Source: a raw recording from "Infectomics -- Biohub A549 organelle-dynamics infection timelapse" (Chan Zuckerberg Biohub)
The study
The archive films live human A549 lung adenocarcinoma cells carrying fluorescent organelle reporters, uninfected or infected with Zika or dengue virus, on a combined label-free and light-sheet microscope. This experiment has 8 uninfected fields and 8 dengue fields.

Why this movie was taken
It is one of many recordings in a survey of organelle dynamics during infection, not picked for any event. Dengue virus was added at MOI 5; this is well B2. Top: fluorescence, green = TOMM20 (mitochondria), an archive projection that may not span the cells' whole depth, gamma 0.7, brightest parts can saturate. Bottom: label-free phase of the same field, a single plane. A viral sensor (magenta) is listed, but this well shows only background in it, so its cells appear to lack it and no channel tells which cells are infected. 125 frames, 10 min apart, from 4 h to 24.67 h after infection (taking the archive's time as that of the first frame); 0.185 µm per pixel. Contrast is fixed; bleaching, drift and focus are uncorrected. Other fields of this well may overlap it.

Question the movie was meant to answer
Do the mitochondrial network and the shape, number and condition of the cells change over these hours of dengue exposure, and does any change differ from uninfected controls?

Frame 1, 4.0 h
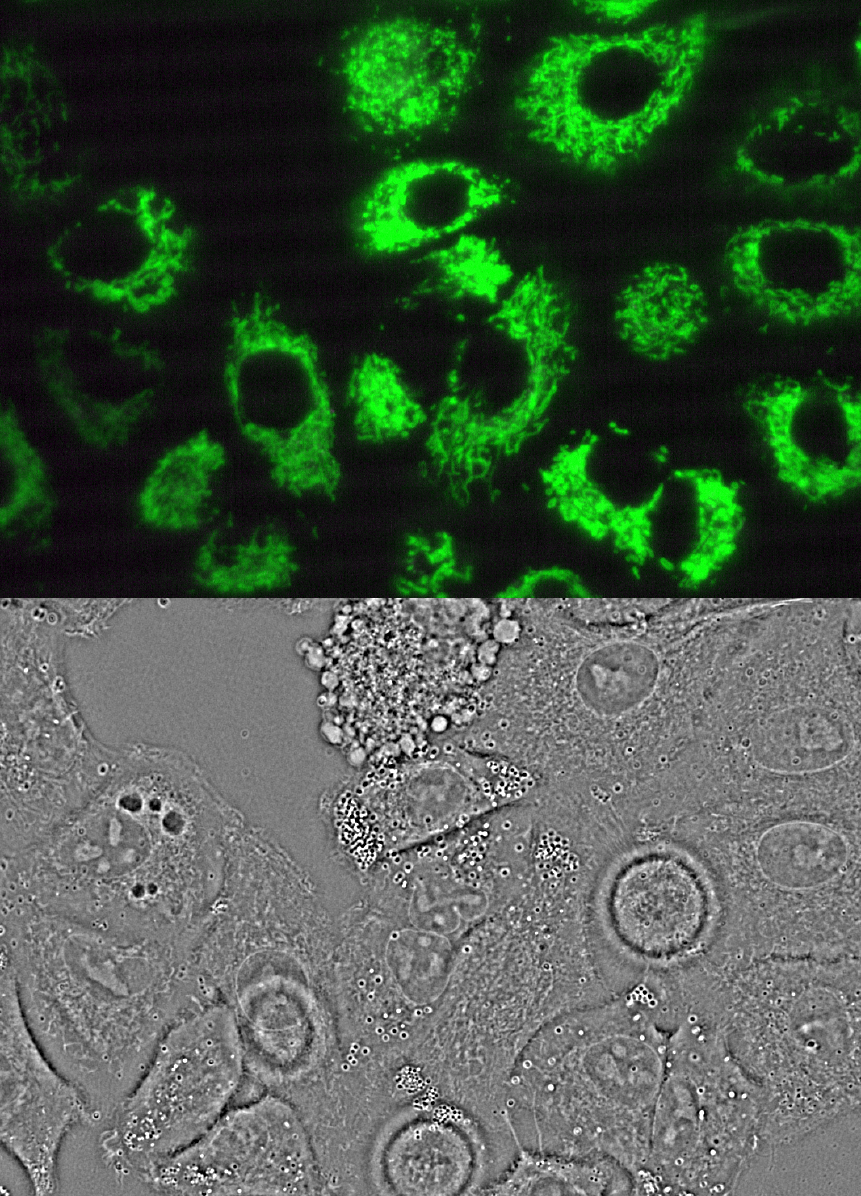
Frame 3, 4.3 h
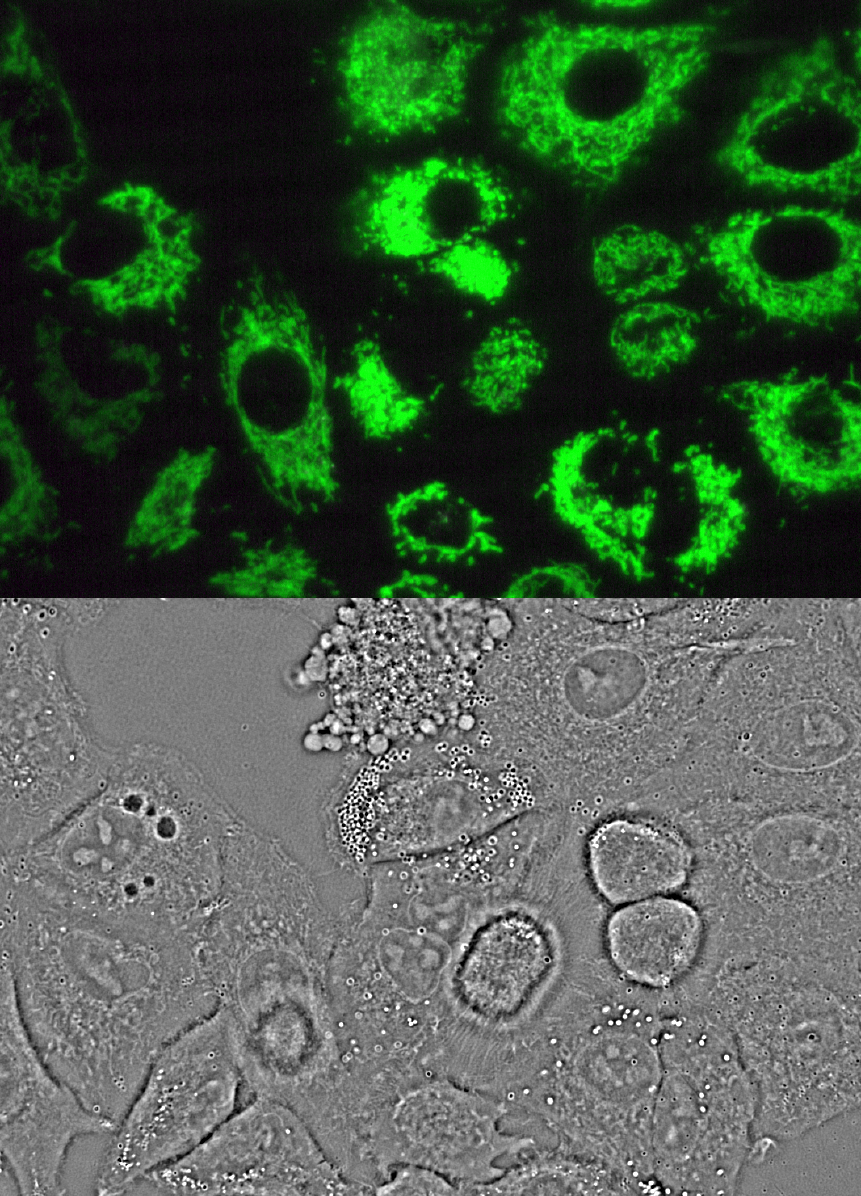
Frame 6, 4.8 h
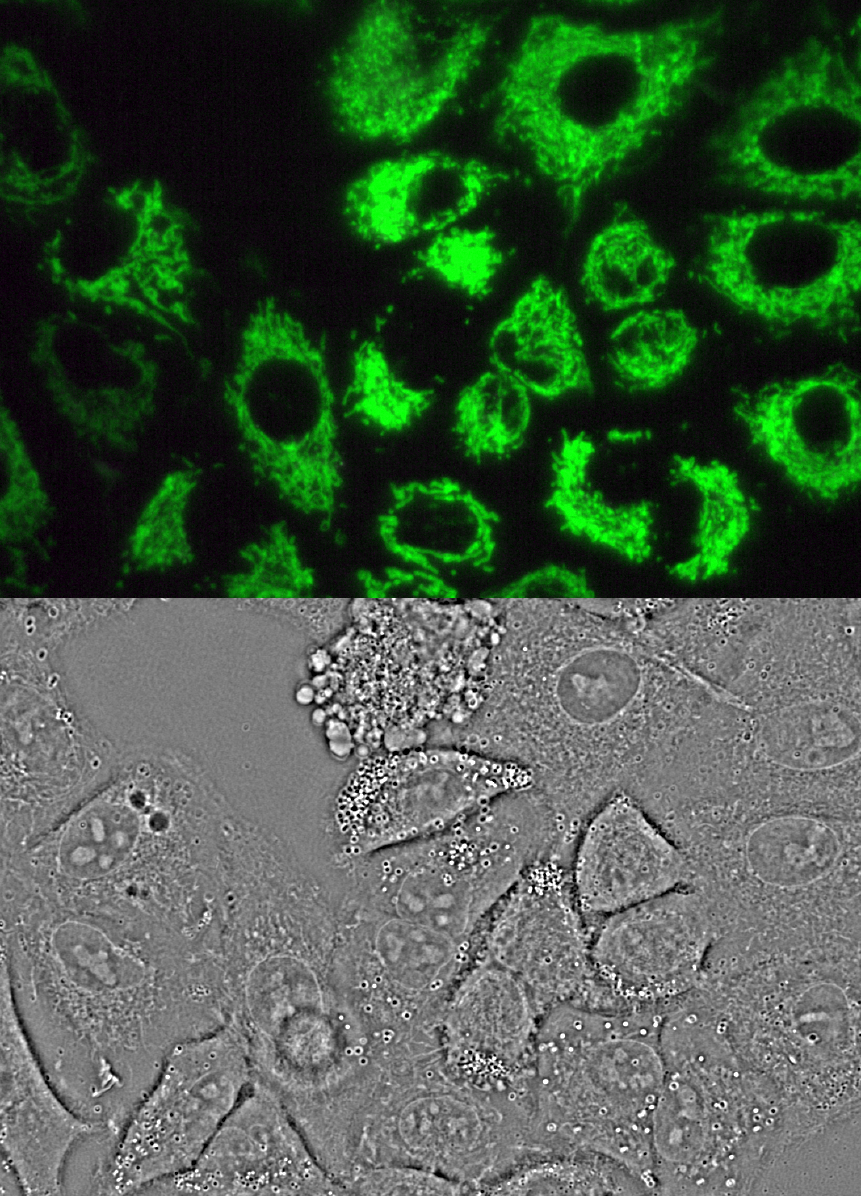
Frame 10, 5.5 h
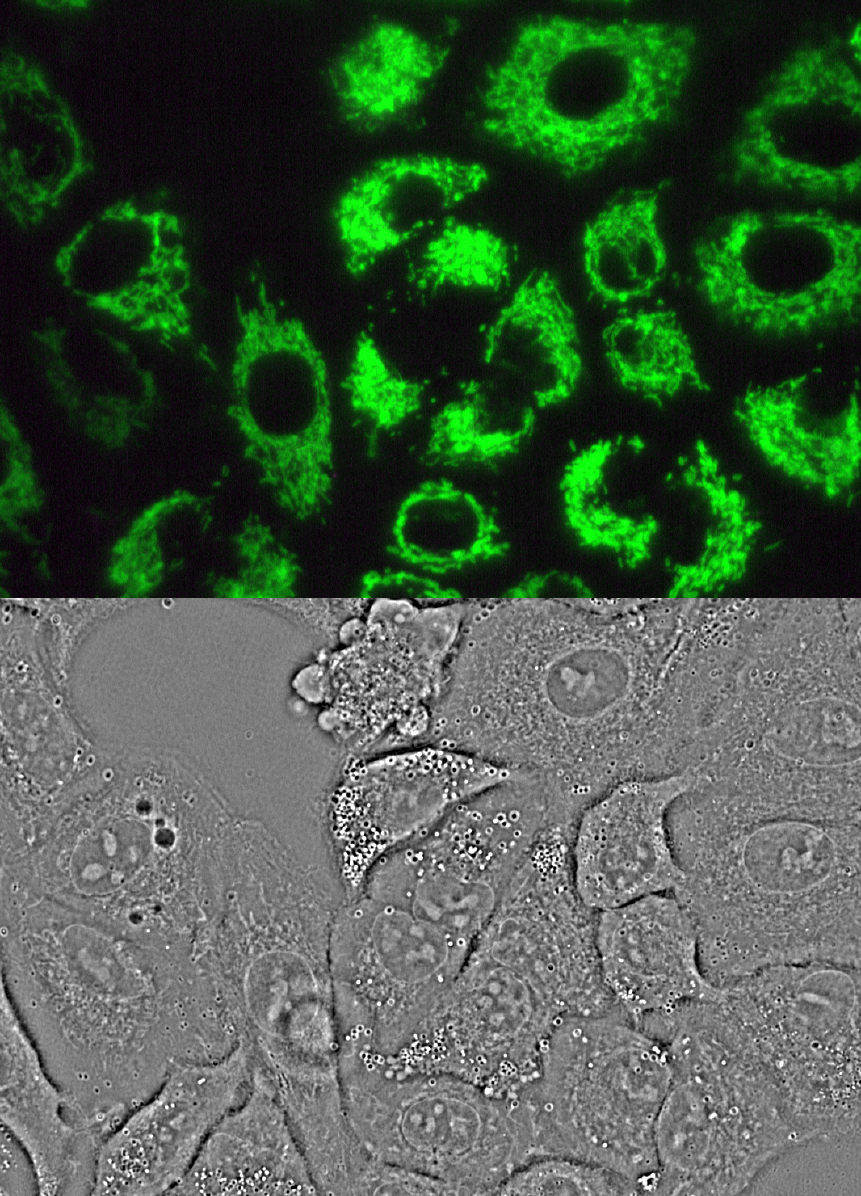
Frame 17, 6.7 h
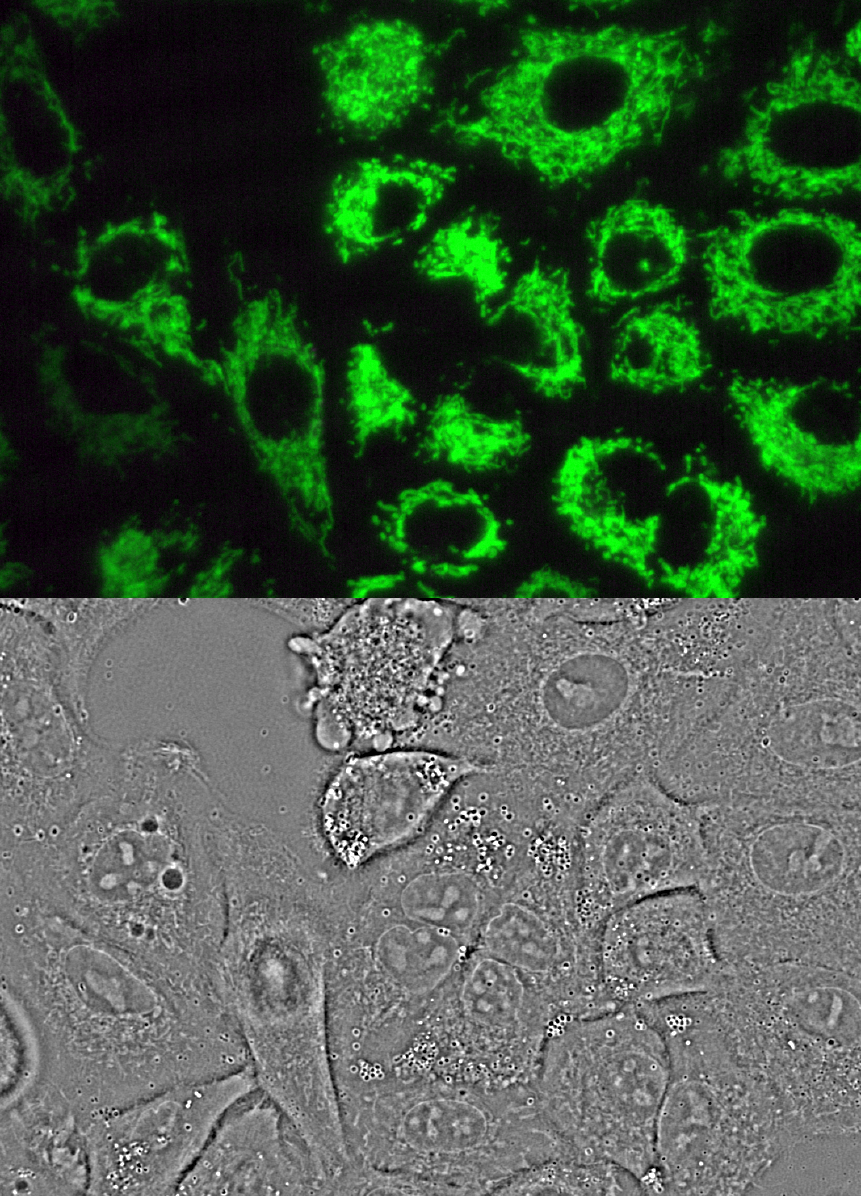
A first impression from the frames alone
Sister fates diverge in the earliest-born pairs but match in pairs born later after virus addition. Seen, by position tracking: of the 4.2 h pair, the lower daughter appears to be the flat cell that collapses near 24 h while the upper stays spread. Of the 4.5 h pair, the lower daughter appears to become the close pair's right-hand cell and collapses at 17.0-17.2 h, while its sister survives to the end. In the 7.2 h pair both die together, in the 7.7 h pair both become round and fail to divide, and both 14.0 h daughters stay poorly spread. Inference: a mother dividing soon after entry holds few viral genomes or replication sites and could split them unequally, whereas a mother dividing later would give both daughters an established infection. Five pairs cannot prove this, the 14.0 h mother was already unusual, and the film ends before some fates are known.

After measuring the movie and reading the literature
Sister-cell deaths show no proven birth-time rule
In dengue-exposed cells the first reader traced most sister pairs correctly, but ten pairs from four fields do not establish that early-born sisters part ways while later-born sisters match: one early pair survives together, and in two late pairs (one of them probable) only one sister collapses.

Do sisters born soon after dengue exposure meet different ends while sisters born later share theirs? Three tests this needs could not be run: viral load per sister, sister concordance in controls, and a null from unrelated neighbours that allows for film ending.

In the main film most of the tracing is right. Of the 4.2 h pair, the lower daughter collapses at 24.0 h and the upper stays flat. Of the 4.5 h pair, one daughter collapses at 17.2 h and its sister is spread at the end. Both 7.2 h sisters collapse in the same ten-minute step at 21.0 h; texture traces agree, and backward tracking returns the dying early cells to their births.

The pattern built on this is weak. The 4.2 h gap is only known to exceed 40 minutes. The 7.7 h and 14.0 h pairs match because all four cells are alive at the end, and the 7.7 h sisters differ in shape for hours. Two early against three late can reach p = 0.10 at best.

Other fields break a strict rule. In B2_001001 a pair born at about 5 h stays spread together. In B2_001000 one daughter of a pair born at about 18.7 h collapses at 22.8 h. In C2_000001 a pair born at about 15.7 h probably does the same at 23.5 h. Across ten scored pairs, 2 of 3 early and 2 of 7 late are discordant (p = 0.33 by hand). That still leans the first reader's way, as do two uncounted pairs in B2_001000, so a modest trend is not excluded. It could also come from longer follow-up of early pairs.

No blebbing collapse was seen in the one control viewed, and late high-contrast area is about four to six times higher in four dengue fields than in two controls. The collapses are plausibly linked to infection; that is inference.

Unequal sharing of viral genomes is reasonable, and asymmetric inheritance is documented for a phage in bacteria (PMC4697819), but nothing here measures it. Correlated sister death times are known in drug-treated cells (PMC6303304). My searches found no dengue sister-fate study.

The best reading, inferred, is variable death times seen through a film that ends before most fates are known, in too few pairs. The 7.2 h synchrony is real but is one pair of neighbours, one bearing a round body. A decisive test would score every pair in all dengue fields with censoring, unrelated neighbours as null, and a viral stain in both sisters.

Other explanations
1. Unequal partition of few viral genomes at early division. For: the 4.5 h pair (gap at least 7.5 h); 2 of 3 early against 2 of 7 late. Against: late divergence, the early B2_001001 pair; viral content unmeasured. About 5%.
2. Longer follow-up of early pairs: they have had more hours to diverge or die (20 h against 6-11 h for the latest). For: it would give the same lean without virus. Against: two late pairs diverge within about 4 h and 8 h of birth. About 12%.
3. Sisters infected independently after division, or one uninfected. For: nothing marks infection. Untestable here. About 8% as cause of a real trend.
4. Lineage error. Not supported for the dying early cells or the 4.2 h sister; the 4.5 h sister rests on the eye alone.
5. Local or contact cause for the synchronous 7.2 h deaths: untested.

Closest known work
Nearest opened: PMC6303304 (passages), leukaemia cells under vincristine, time-to-death of sister cells strongly correlated. Same: sister death timing by live imaging. Differs: drug, no virus; the passages read do not treat concordance against division time.
PMC4697819 (passages): phage P22 carrier state inherited by one daughter; virus-free siblings in about 41% of 114 lineages. Same: unequal viral inheritance. Differs: bacteria, DNA episome, not dengue.
PMC9640912 (passages): live reporter of dengue infection in single U2OS cells; passages returned do not treat sisters.
PMC5826272 (abstract only): extreme heterogeneity of dengue RNA between cells.
PMC6139340 (abstract only): times to divide, die and differentiate in B-cell sibling pairs.
Spencer et al. 2009 (sister divergence in TRAIL death) is recalled only; the id tried was not available.
What is left as new: nothing established; a birth-time rule for dengue sisters was not found in print, but it is not shown here either.

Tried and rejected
Artefact check: fates were read in single-plane phase, not in the TOMM20 projection, so projection did not make the collapses; green served only as a second tracking channel. A single plane can hide a cell under another (the 7.2 h round body). Excerpting matters: other fields were viewed every third frame, so birth times there are good to about 20-30 min and a lineage could be misread between frames. The film's end (censoring) could by itself make pairs look divergent or matched.
Texture traces use fixed windows that take in neighbours: the 4.5 h sister's rises to 43.8 at frame 121 and the 7.2 h upper's reached 42-43 at frames 77-81 without collapse by eye; the B2_001000 lower cell already read 43-51 before collapse.
The automatic object detector is not a death count: it flags 3-5 large objects in controls, while no blebbing collapse was seen in the control viewed.
Tracker failures: B2_001001 15.5 h lower daughter lost; C2 backward step 0.02; low scores are also reached in B2_001001 upper (0.26).
Pictures ran out: crops in checks were never seen. A right-edge division in the main movie was unresolved, and the survey of other fields was not exhaustive, so the ten pairs are not a random sample.

